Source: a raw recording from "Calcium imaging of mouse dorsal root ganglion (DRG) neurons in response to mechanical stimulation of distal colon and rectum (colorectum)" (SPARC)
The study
The authors image DRGs ex vivo, still connected to the colorectum, to characterise how colorectal sensory neurons respond to mechanical and chemical stimuli and where they lie in thoracolumbar and lumbosacral ganglia.

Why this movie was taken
It is one of many routine recordings, not chosen for its content and possibly uneventful. It shows the L6 DRG of a male mouse (13.5 weeks, saline group). VGLUT2 sensory neurons express GCaMP6f (brighter when calcium rises); only a small share of a ganglion's neurons serve the colon. The stimulus, read from the file name, is fluid flow along the colorectal lining (mucosal shear); onset times are not recorded. Top: widefield fluorescence, reduced in size. Bottom: same field, aligned, showing each spot's rise over baseline relative to its surroundings (black none, white 7%), lightly smoothed; it hides field-wide changes, and focus shifts, movement, drifting debris or dust on the optics can light it up. 180 frames, one kept in 10 of 1800, so brief events can be missed. No time stamps; complete recordings of this series last about 30 to 35 s. Scale unknown.

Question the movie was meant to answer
Do any cells in this ganglion change their calcium signal during the recording with mucosal shear, and if so which, when and for how long?

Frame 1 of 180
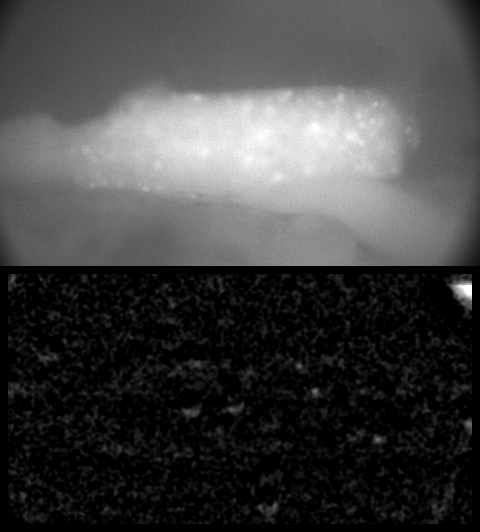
This is an L6 dorsal root ganglion, a cluster of sensory cell bodies on the route from the periphery to the spinal cord, kept alive ex vivo with its nerve still reaching the colorectum. The ganglion is the bright, elongated body, and nerve or root tissue continues from its tapered end and beneath its blunt end. VGLUT2 neurons carry GCaMP6f. When a colonic ending is deformed, mechanosensitive channels depolarise it, spikes travel up the axon, and those invading the soma open voltage-gated calcium channels. In other GCaMP6f neurons the signal rises within tens to hundreds of milliseconds and decays more slowly. Here, flow over the mucosa tests which afferents sense shear; only a few somata should be wired to the colon, so sparse responses are expected.

The ganglion looks mostly quiet now. Many somata stand out, especially toward the blunt end, but their steady brightness reflects indicator level, resting calcium and depth, not firing. A few weak spots in the change map fall within the ganglion, one over a bright soma in the blunt half; these could be slightly raised calcium or small shifts in focus, and one frame cannot tell. The strongest signal lies in the bath at a vignetted corner, beyond any neurons, so it is not a cell response.

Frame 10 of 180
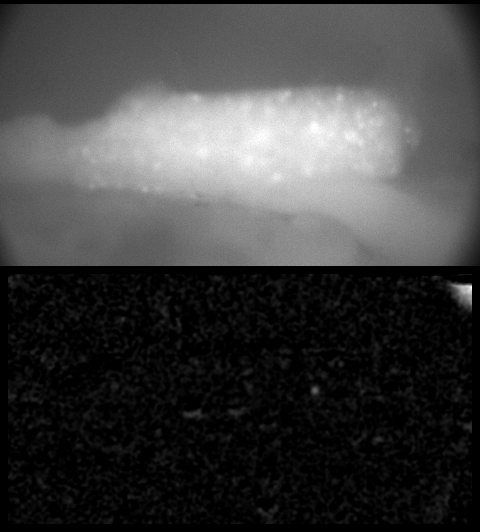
The ganglion stays nearly silent over this stretch, about 1.5 s, and no soma shows the abrupt rise expected from a burst of spikes. The bright soma in the blunt half is the best candidate for real activity. It remains about 2% above baseline throughout, as a compact spot matching its cell body. A neuron with modestly raised calcium, perhaps from low-rate firing, would look like this, but so would a bright cell lying slightly differently in focus.

Two other compact signals are decaying. A small point toward the upper margin falls from about 2% to nothing by frame 9, and a spot near the blunt end's lower corner brightens to about 3% by frame 3, then loses more than half. Both decline mostly while the tissue is still, so calcium clearing after earlier firing fits better than movement, although an effect of the recording starting is possible.

At frame 9 the preparation abruptly begins to move, and the mid-ganglion crescents weaken with it, as optical marks would. Another shear recording of this ganglion starts moving at the same frame, so this probably marks the start of flow, but the stimulus itself is not recorded.

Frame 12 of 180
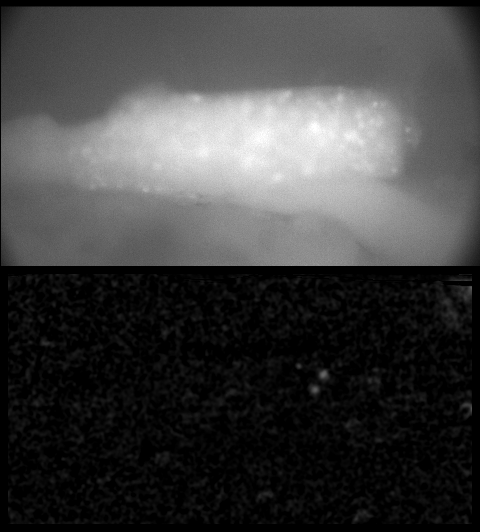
A second neuron raises its calcium, close beside the persistently lit bright soma and slightly toward the ganglion's upper margin. Its compact, soma-sized signal is absent at frame 9, emerges at frame 10 and strengthens with each sampled step (about 0.2 s if the recording lasts 30 to 35 s), reaching about 2.5%. That fast onset and continued climb fit calcium entering through voltage-gated channels as spikes reach the cell body. The rise is only a few percent, probably because out-of-focus fluorescence dilutes it; the cell does not stand out in the raw image.

The rise begins one or two steps after the preparation starts to move. That is the order expected if flow both tugs the tissue and excites colonic endings, but it also means a focus change cannot be dismissed. The bright soma next to it holds steady while the second cell climbs, which argues for a change in one cell. The mid-ganglion crescents disappear with the movement, supporting their reading as artefacts. The small point nearby, dark since about frame 8, also strengthens.

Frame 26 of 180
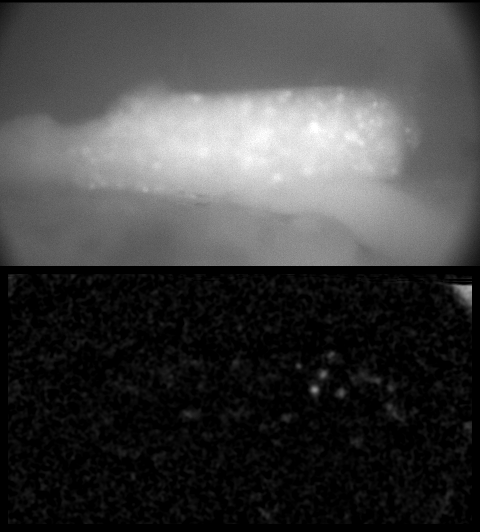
More neurons in the blunt half are raising their calcium, one after another over roughly 2.5 s. The second neuron peaks at frames 15 to 16, about a second after its onset, and then sags slowly, as expected if firing slows and calcium is cleared, while the bright soma beside it strengthens by about half and holds. A third compact, soma-sized signal emerges just toward the blunt end from them near frame 14, builds over roughly a second and persists. A possible fourth, nearer the lower margin, brightens weakly from about frame 17. A faint spot at the upper margin appears late.

The small point has outlasted several alignment shifts, so a real, weak cell signal now looks likelier. These compact spots keep their places while the tissue moves back and forth, which argues against simple jitter. Slow focus change remains possible, especially for the diffuse patches over the crowded blunt end.

Such staggering is too slow for conduction delays alone; differing thresholds or a building stimulus are guesses. All of this recruitment follows the start of movement at frame 9, so shear is a likely drive, though its timing is inferred.

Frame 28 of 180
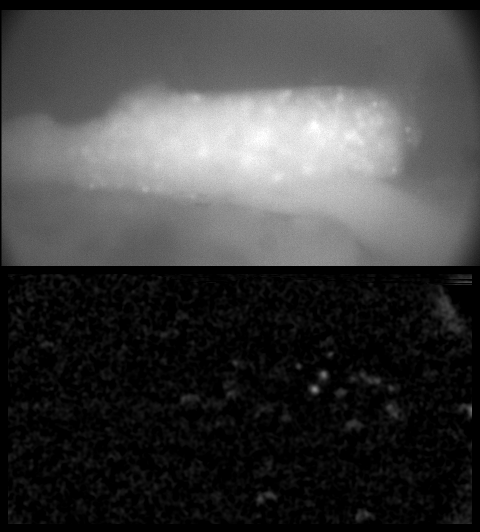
The two neighbouring neurons, the bright soma and the second cell to respond, keep their calcium raised through the largest displacement so far. Over about 0.4 s the alignment offset grows and the bath-corner artefact breaks up, yet both signals stay compact, in place and almost unchanged. That makes simple sideways movement a poor explanation for them; sustained firing, or calcium still being cleared, fits better. The small nearby point also survives, though weakly.

The third cell, toward the blunt end, loses about a third of its signal over the same two steps. GCaMP6f could decay this fast once spiking stops, but the dimming tracks the movement, so masking is likelier. The upper-margin spot shrinks to a faint fleck, and new diffuse patches appear beyond the ganglion, where no somata are seen, so that spot remains doubtful.

This shift is not a new event but one beat of a back-and-forth movement that began at frame 9, with peaks every three to four sampled steps. Flow pulling on the attached colon and nerve is a plausible cause, but the movie does not show it.

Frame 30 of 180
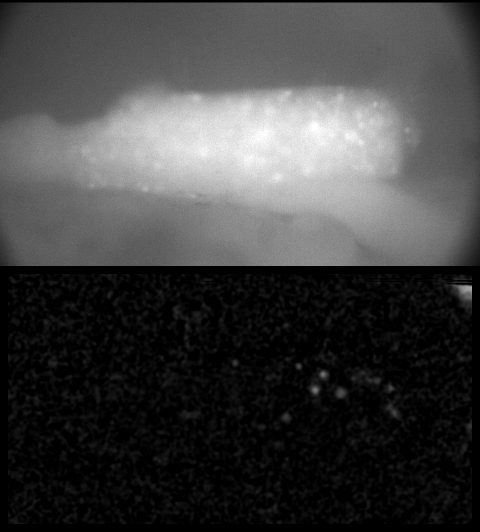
The third neuron, just toward the blunt end from the bright pair, regains its full signal, becoming compact and clear within about 0.4 s as the preparation shifts back. Renewed spiking could lift GCaMP6f this quickly, but diffuse patches beyond the ganglion and the broad one at its blunt end vanish at the same step. More probably its calcium stayed up throughout and movement briefly masked it. The upper-margin spot disappears instead and now looks more like an artefact.

The bright soma and second cell remain raised, dimming only slightly, no more than movement could explain. The small nearby point also holds. The weak, soma-sized spot nearer the lower margin, present since before frame 26, is slightly stronger over both steps. It is probably a further active neuron, with a rise of only about 1%, so focus could still explain it. No cell is newly recruited here.

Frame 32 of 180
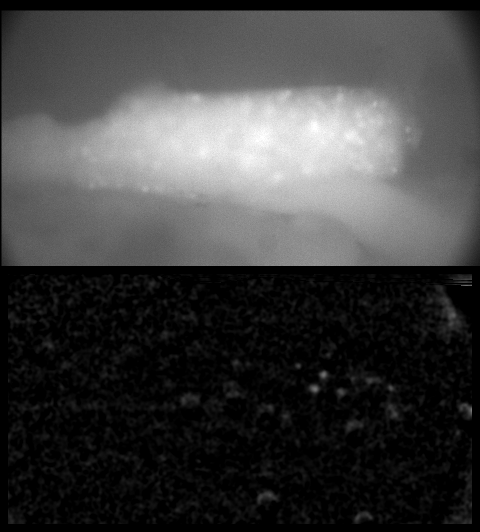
The bright soma and the second cell beside it keep their calcium raised through another shift of the preparation, as large as the one at frame 28. Both stay compact and in place over about 0.4 s, with the second cell dimming only slightly. They have now survived every beat of the movement since frame 13, so continued low-rate firing or slow calcium clearance remains the best reading. The small nearby point also persists.

The third neuron, toward the blunt end, dims over both steps but remains visible. As at frame 28, its loss follows the movement, so masking is likelier than calcium clearance. The weak spot near the lower margin blurs and loses about a quarter of its signal, yet does not vanish, so it probably follows the same rule.

Mid-ganglion crescents return, and similar arcs appear over the nerve or root tissue below, where no somata are seen; these are probably marks on the optics displaced by alignment, not newly recruited neurons. What moves the tissue is not shown.

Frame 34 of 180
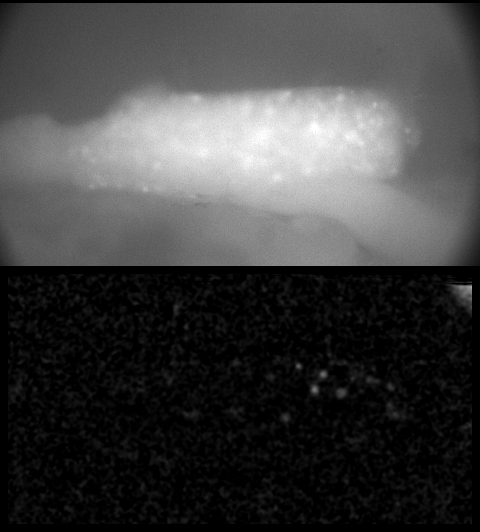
The same small group of neurons in the blunt half keeps its calcium raised as the preparation settles back. The bright soma and the small nearby point stay steady, while the second cell dims slightly. In these cells calcium entry probably still nearly balances clearance, or clearance is slow, after a rise that began seconds ago. The mid-ganglion crescents and the arcs over the nerve or root tissue fade as the alignment returns, confirming that they were not cell responses.

The third neuron, toward the blunt end, becomes round and clear again, as it did after the frame 28 shift. This repeat favours sustained calcium that movement masks over fresh bursts of spikes.

The weak spot nearer the lower margin also firms up in place as the displacement reverses, behaving like the third neuron. It is probably a fifth, weakly active neuron, though focus could still explain it. No neuron is newly recruited in this step.

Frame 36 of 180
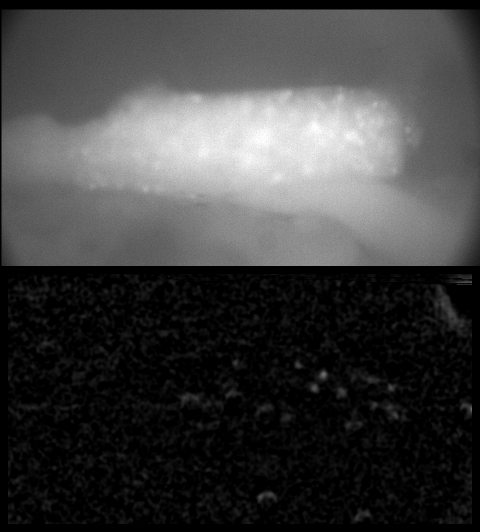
The neurons of the bright pair keep their calcium raised through another displacement, while a faint new soma-sized signal appears in the crowded blunt end. At the jump, which takes about 0.2 s, the second cell stays compact and slightly stronger, while the third neuron and the small nearby point dim; masking by movement fits better than a shared loss of firing. The bright soma also dims, but its decline starts a step before the jump, so its calcium may really be falling. The possible fifth neuron, nearer the lower margin, blurs but does not quite vanish. The new signal, near 1%, is present just before the jump as well as after it, but is too weak and recent to be called firing with confidence.

The mid-ganglion crescents and the arcs over nerve or root tissue return, as expected of displaced optical marks.

The movement has repeated since frame 9, with peaks every three to four sampled steps, roughly 0.6 to 0.8 s, although sparse sampling could alias a faster beat. An excised ganglion has no heartbeat or breathing to move it, so pulsing flow is a plausible guess. The neurons' sustained calcium does not follow this rhythm.

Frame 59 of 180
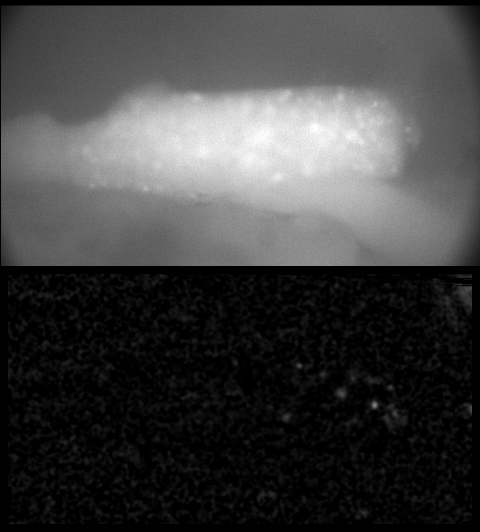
The active group is changing membership over roughly 4 s: the bright pair's calcium falls while another neuron's rises. The bright soma fades first, over about 2 s, reaching baseline near frame 48 and staying there. The second cell holds longer, then declines to less than half its frame 36 level, still detectable at frame 59. Spiking has probably slowed in both, letting pumps and mitochondria clear calcium faster than it enters. Focus drift is less likely, since the third neuron between them and the blunt end keeps its signal, as does the small point.

The new cell, in the crowded blunt end, flickers near 1% until about frame 43, then doubles within about 0.5 s and reaches nearly 3% as the pair fades. Its compact, soma-sized signal survives both displaced and settled positions, unlike the crescents, so it is probably a real calcium rise.

The back-and-forth movement continues throughout, so the pair fades while the presumed flow goes on. Adaptation of their endings would fit; the late riser could have a higher threshold or be firing spontaneously, and the movie cannot separate these.

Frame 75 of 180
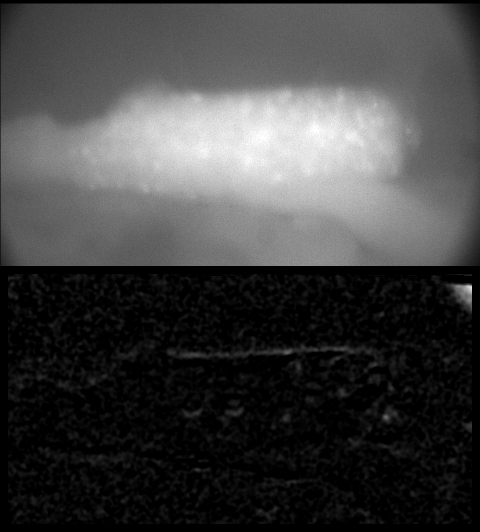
Activity in the crowded blunt end passes from one neuron to a neighbour. The cell that strengthened by frame 59 loses its calcium signal within about a second, then shows a weak return lasting under a second around frame 69. As it falls, a soma just beyond it, toward the blunt end and lower margin, rises over about a second to 3% and is still raised at frame 75. The third neuron and the small point keep their places, so this is probably a second cell firing as the first stops, rather than one signal displaced; a local focus change remains possible.

The second cell of the bright pair sinks below detection near frame 68. A weak signal returns at the bright soma, peaks near frame 71 and fades again, as a short bout of low-rate firing would. The possible fifth neuron also persists, which supports real activity.

At the end the surviving signals dim together while the ganglion's upper edge and the crescents light up, so movement explains this better than simultaneous calcium clearance.

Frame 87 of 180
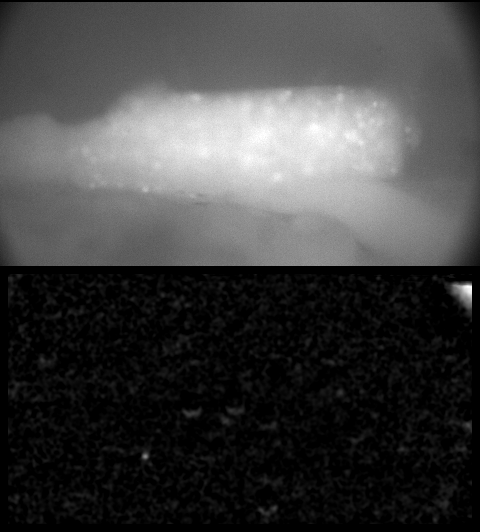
Calcium rises in a neuron far from the earlier group, at the lower margin of the tapered half, while the blunt-half neurons fall quiet. The new cell is barely detectable early on, then strengthens over about 1.5 s into a compact point matching a small soma that also stands out in the raw image. A steady climb suggests calcium accumulating over successive spikes rather than from one brief burst. It holds its place through changes of alignment, but the nearby margin also looks sharper than at frame 75, so focus could add to it.

The upper-edge line vanishes as the tissue settles, and the blunt-half signals briefly clear. They then fade over 1 to 2 s: the soma near the blunt end and the possible fifth neuron are lost, leaving the third neuron barely visible. Slower firing with calcium clearance fits, although a gradual focal tilt could dim one end while sharpening the other. The crescents remain optical marks. Shear cannot be assigned as the cause.

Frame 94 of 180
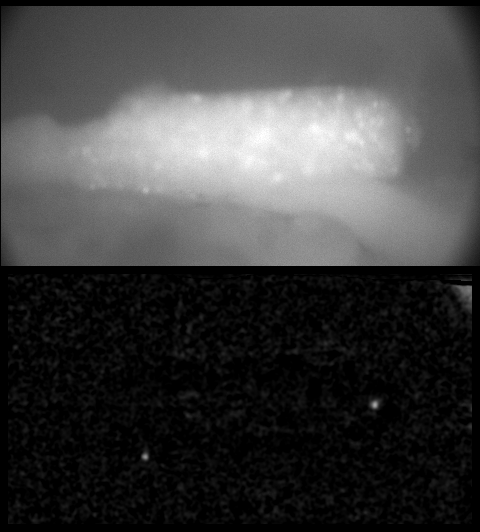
A neuron in the crowded blunt end switches on sharply, giving one of the cleaner calcium rises so far. Its soma is silent at frame 87, faintly raised one sampled step later and strong by frame 91, a climb of about 0.4 to 0.6 s to nearly 4%. It then holds a plateau of at least 0.5 s. Fast entry followed by a plateau fits a train of spikes opening voltage-gated channels, with continued firing or GCaMP6f's slow decay sustaining the signal. The rise precedes the main alignment shift and crowded neighbours stay dark, so movement or focus is a poor explanation. It sits at the same place as the cell that was active at frame 59, so this is most simply the same neuron firing again after a silence of several seconds.

The tapered-half neuron stays raised throughout, including through the shift that erases the mid-ganglion crescents, which strengthens the case for real activity there. The third neuron's remaining trace is lost. The cells recruited early are therefore quiet while these two are active, although the tissue is still moving, so a single shared drive does not explain the pattern.

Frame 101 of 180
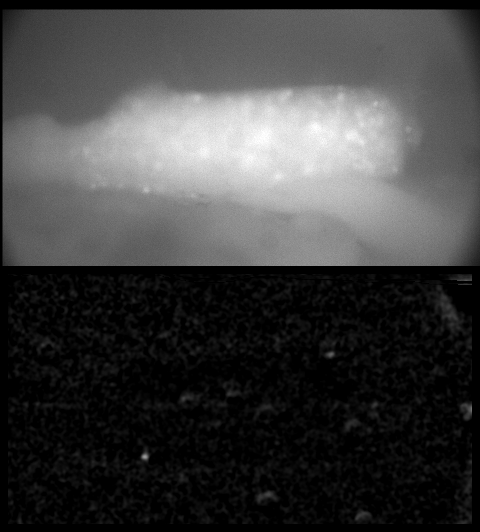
The blunt-end neuron that switched on around frame 90 is now switching off. Its calcium holds near plateau for about 0.4 s, starts to fall by frame 97 and is almost gone by frame 101, so the whole episode lasts roughly 2 s. A fast rise, plateau and decay over about 0.8 s fit a spike train that slows or ends, after which pumps and mitochondria clear the calcium and GCaMP6f releases it. The preparation shifts during the fall and the crescents return, but the signal keeps shrinking after they have stabilised, so movement alone is an unlikely cause.

The tapered-half neuron stays raised and compact throughout, so the two cells do not share an offset; it may be firing longer or clearing calcium more slowly.

A small signal emerges at the upper margin of the blunt half over the last steps. It arises with the shift, at an edge, so displacement is as likely as a new response. Shear onset remains undated.

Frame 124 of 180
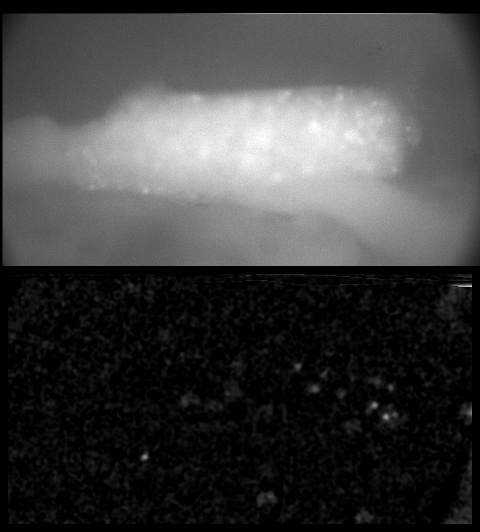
Calcium rises in a staggered group of neurons in the crowded blunt end, the densest recruitment there so far. One soma, close to the blunt end, becomes clear by frame 109, stays strong for roughly 2 s and has dimmed by about half at frame 123. Two neighbours, nearer the lower margin, emerge around frames 114 to 116; one, the cell of frames 59 and 91, peaks near frame 119, while the other, the cell of frame 75, is still strengthening as the first soma declines. These different time courses fit separate spike trains better than a shared displacement. Movement is at its largest here and modulates the first soma's signal, but that soma stays raised at both extremes of the swing.

The early group also returns: the small point climbs slowly from about frame 112 to 2%, the bright soma to a similar level, and the second and third neurons more weakly. Renewed firing could do this, but a slow focus shift could restore several cells at once. The tapered-half neuron stays raised throughout.

The upper-margin spot outlasts frame 101 by over 2 s, then vanishes as the alignment shifts, so displacement remains likely. The return as the movement grows would fit a stronger pull or flow on the gut, but that is a guess.

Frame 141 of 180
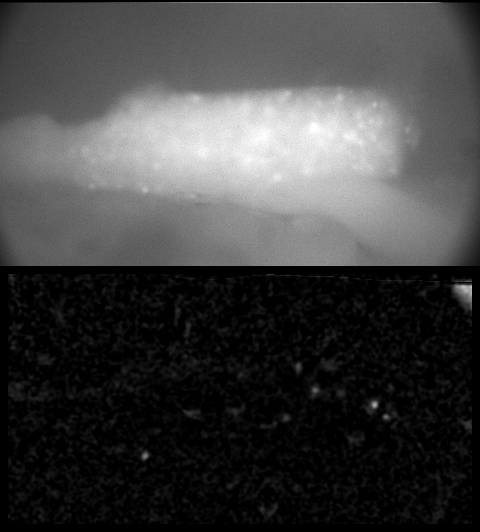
A neuron in the crowded blunt end falls silent and then fires again, while its close neighbour toward the lower margin stays active. The first cell, the one that peaked near frame 119, sinks below 1% by frame 131, climbs again from 134 and is strongest at 140, a gap of roughly 1 s. Its neighbour stays near 3% through both the gap and the climb, dimming only in the last step. Independent changes in adjacent somata fit separate spike trains, with calcium cleared between bursts, better than movement or focus.

The bright soma and the small point keep their calcium raised, so their return now looks more secure, and the third neuron is weakly raised. The second cell's return was brief; it is back at baseline by about frame 130. The tapered-half neuron persists. An upper-margin spot that comes and goes with the movement until about frame 137 remains doubtful, and the possible fifth neuron reappears from about frame 127.

At frame 141 the back-and-forth movement stops almost at once, after running since frame 9. Another shear recording of this ganglion stops moving within a step of this frame, so the flow has probably just been switched off, though no stimulus record confirms it.

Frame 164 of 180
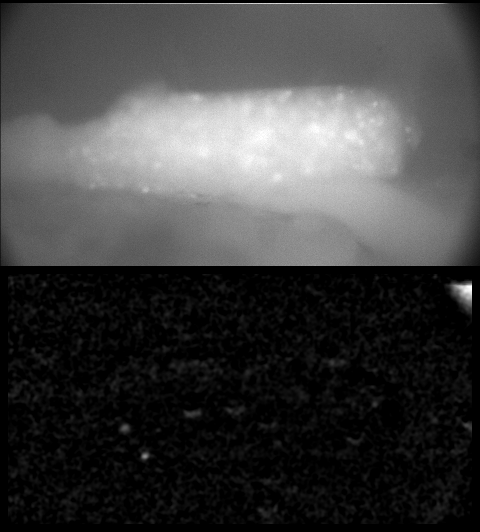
The blunt-half group falls silent together just after the movement stops. The soma nearest the blunt end is dark by frame 143, the small point and third neuron by 144, and the neighbour of the repeatedly firing cell by about 145; the bright soma takes until about 148, and the possible fifth neuron fades slowly over similar steps. The repeatedly firing blunt-end cell is last, gone by 150. A drive that has ended, with calcium then cleared, explains a decay of about a second in cells that fired at different times before. A step in focus could dim several cells at once, but most other somata barely change, and the tissue is now still, so masking by movement cannot explain seconds of silence.

In the tapered half, the lower-margin neuron remains raised, so it does not share this offset. A second soma, deeper inside the ganglion and toward its tapered end, rises at about frame 148, falls to about half by 159 and recovers by 164. Two bouts of firing would fit; its broader, softer signal suggests a deeper cell. The repeatedly firing cell also shows a faint rise of 1.6% near frame 162, lasting under a second in still tissue, which may be a few more spikes.

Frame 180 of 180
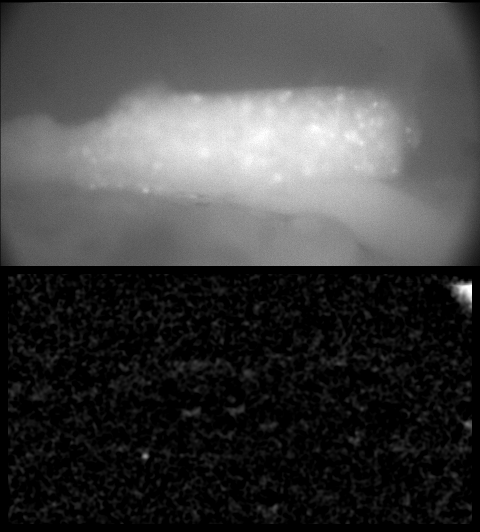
The deeper soma in the tapered half is switching off, leaving one neuron with clearly raised calcium as the recording ends. Its soft signal weakens from frame 167, is near 1% at 170 to 173 and reaches baseline by about 176, a decay of roughly 2 s, while the tissue is still. That gradual fall without a shift fits spiking that has stopped and calcium being cleared, and supports two separate bouts of firing.

The neighbouring neuron at the lower margin stays compact and raised to the end, roughly 16 to 18 s after frame 87 and at least 6 s after the movement stopped. Sustained firing or very slow clearance could explain this, but so could slow focus drift sharpening a bright cell; surviving sideways shifts does not exclude that.

The rest of the blunt half remains quiet. The repeatedly firing blunt-end cell loses its faint rise of frame 162 by 167 and flickers again near 170, at the limit of detection. Overall, most blunt-half neurons changed calcium only within, or within about a second of, the period when the preparation moved, which probably marks the flow; the two tapered-half neurons did not follow it.

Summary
L6 DRG neurons can signal colorectal shear when deformed endings fire and spikes invade the soma, letting in calcium that GCaMP6f reports. Most somata stayed near baseline; about ten sites probably changed. Times assume a 30 to 35 s recording. The preparation was still, moved back and forth from frame 9 to 140 (about 1.5 to 27 s), then was still again. A bright soma in the blunt half was slightly raised from the start. Its neighbour rose at frame 10, just after movement began, and a third neuron and weaker cells followed by about 4 s. The bright soma reached baseline by 8 to 9 s and its neighbour by 11 to 13 s. Two cells in the crowded blunt end fired at different times, one in four main episodes. Most of the early group faded near 14 to 17 s and returned from about 19 s. Nearly all blunt-half signals ended within about 1.5 s of the movement stopping. A lower-margin neuron in the tapered half rose at about 13 to 17 s and stayed raised; a deeper neighbour showed two bouts after the stop.

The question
Yes, probably, for several cells. The bright soma's neighbour was raised at frames 10 to 68 and weakly at 114 to 126; the third neuron at 14 to 88 and 119 to 142; the small point at 11 to 88 and 112 to 143; one blunt-end neuron at 35 to 63, 88 to 102, 113 to 131 and 134 to 149, and its neighbour at 59 to 86 and 112 to 144. The tapered-half neuron was raised from 78 to 180. Stimulus times are not recorded, but another shear recording of this ganglion moves over the same frames, so the movement probably marks the flow. In that recording, and in a probable distension recording at this depth, the second and third neurons light up again, the third most clearly. That is expected of muscular-mucosal colorectal afferents, which respond to both stimuli [PMC6513768]. Focus change remains possible, but most other somata barely changed when movement began or ended.

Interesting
1. The tapered-half neuron rose midway and stayed raised for at least 6 s after movement stopped, when the blunt-half cells had gone quiet. It could be firing spontaneously, clearing calcium slowly, or drifting into focus. I am fairly sure of the signal, unsure of the cause. Longer recordings, focal stacks and soma or axon recording would test this.

2. One blunt-end neuron fired in repeated episodes of about 2 to 5 s while its neighbour followed a separate course. Intermittent firing under a steady stimulus, pulses in the gut wall or spontaneous bursting could do this; interaction through satellite glia is speculative. My confidence is moderate for the episodes, low for interaction. Full-rate imaging, no-flow controls and gap-junction block would help.

3. The movement beat every three to five sampled frames at first and every two to three later, so its true rate may be aliased. It might itself excite neurons or tilt the focus, and several cells went quiet around when it was smallest. I am confident of the movement and of its link to the activity period, not of the cause. Logged flow, flow through a tube bypassing the gut, and gentle nerve traction without shear would separate these.

